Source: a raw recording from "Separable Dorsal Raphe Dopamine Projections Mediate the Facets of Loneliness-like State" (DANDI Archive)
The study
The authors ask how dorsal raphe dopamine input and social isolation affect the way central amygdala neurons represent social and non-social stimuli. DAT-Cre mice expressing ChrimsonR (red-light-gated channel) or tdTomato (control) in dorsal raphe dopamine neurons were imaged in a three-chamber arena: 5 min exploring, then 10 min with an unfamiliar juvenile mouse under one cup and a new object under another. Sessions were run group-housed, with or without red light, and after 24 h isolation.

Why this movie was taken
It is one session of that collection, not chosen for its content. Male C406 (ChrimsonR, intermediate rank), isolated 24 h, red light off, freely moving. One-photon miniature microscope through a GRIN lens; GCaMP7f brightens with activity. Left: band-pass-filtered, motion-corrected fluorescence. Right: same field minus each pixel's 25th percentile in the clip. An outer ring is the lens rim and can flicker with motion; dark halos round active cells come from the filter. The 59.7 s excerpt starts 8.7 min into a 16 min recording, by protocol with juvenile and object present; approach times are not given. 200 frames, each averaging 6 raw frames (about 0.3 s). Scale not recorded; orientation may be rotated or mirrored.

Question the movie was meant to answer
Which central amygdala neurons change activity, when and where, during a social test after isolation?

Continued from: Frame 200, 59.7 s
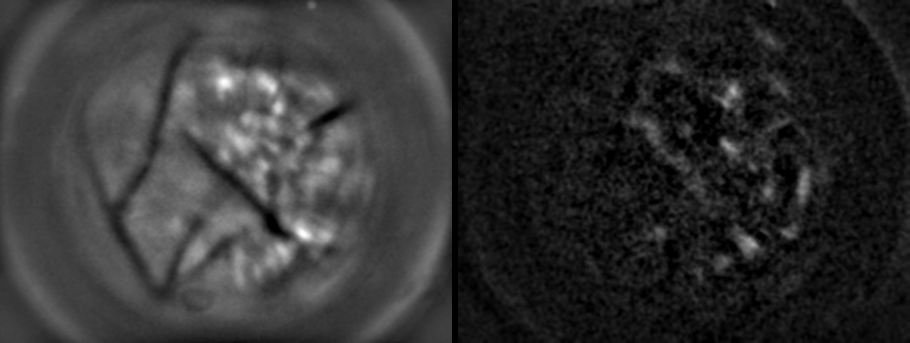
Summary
Central amygdala neurons, mostly GABAergic, inhibit one another and project to centres controlling approach, avoidance and freezing. Here GCaMP7f shows small, changing groups active for seconds at a time while most labelled neighbours stay near baseline. A central neuron leads from 0 s and is joined by others by 2.1 to 3.3 s; the group fades over the next eight seconds. One neuron beyond the large vessel then dominates, with a cell past that vessel's end and two at the cluster's far margin active from about 13 s. Activity returns to the main cluster from 20.7 s, first as a pair, then at the short vessel's inner end, the outer border by 29 s and a deeper cell from 29.4 s. After a lull near 36.6 s, the brightest soma and another neuron start together at 38.4 s. Two neighbours climb from about 41 s, a third joins at 44.1 s, and a second cell beyond the vessel peaks near 46 s. As these fade, the first cell beyond the vessel returns at 52.5 s, and other signals last to 59.7 s. Several sites are used twice. Staggered but overlapping responses fit shared, slowly waning drive, though its source is unseen.

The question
Partly. The movie shows where and when neurons changed activity: the central neuron (0 to about 10 s), the cell beyond the large vessel (11 to 23 s, again from 52.5 s), the short-vessel neuron (21 to 31 s, again 44 to 50 s), the brightest soma (38.4 to 45 s) and the neighbouring pair (from about 41 s). These are secure, because they held their places through changing vessel edges and were too large for the small tissue shifts. The cell nearest the large vessel at 54 to 59.7 s is less certain, since its level also follows the vessel. The movie does not show whether any response was social. It contains no mouse position, no approach times and no group-housed or light-on comparison, so neither stimulus selectivity nor an effect of isolation or dopamine can be judged.

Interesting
1. Neighbours rise and fall together (41 to 51.6 s). Local inhibition may be weaker than shared drive at these moments. Confidence is moderate for the co-activity, since scattered light could inflate it, and low for the cause. Source extraction with neuropil correction, then pairwise correlations against distance and shuffled data, would test it; silencing inputs would test the drive.

2. The same sites are used again within the minute, sometimes together (two neurons at 2 s and 20.7 s) and sometimes with new partners (the short-vessel neuron at 21 s and 44 s). Recurring inputs, such as repeated approaches, could do this, with cells sharing only some of them. Confidence is high for the closest matches, moderate for the rest, and low for the cause. Whole-session ensembles aligned to tracked behaviour would test it.

3. The group beyond the large vessel holds at least two neurons with different timing: one active at 11 to 23 s and from 52.5 s, the other with the main-cluster pair at 45 to 51 s. They may have separate inputs or be different cell types. Confidence is high that they are two cells, low on why. Histology with PKCδ and somatostatin labelling would help.

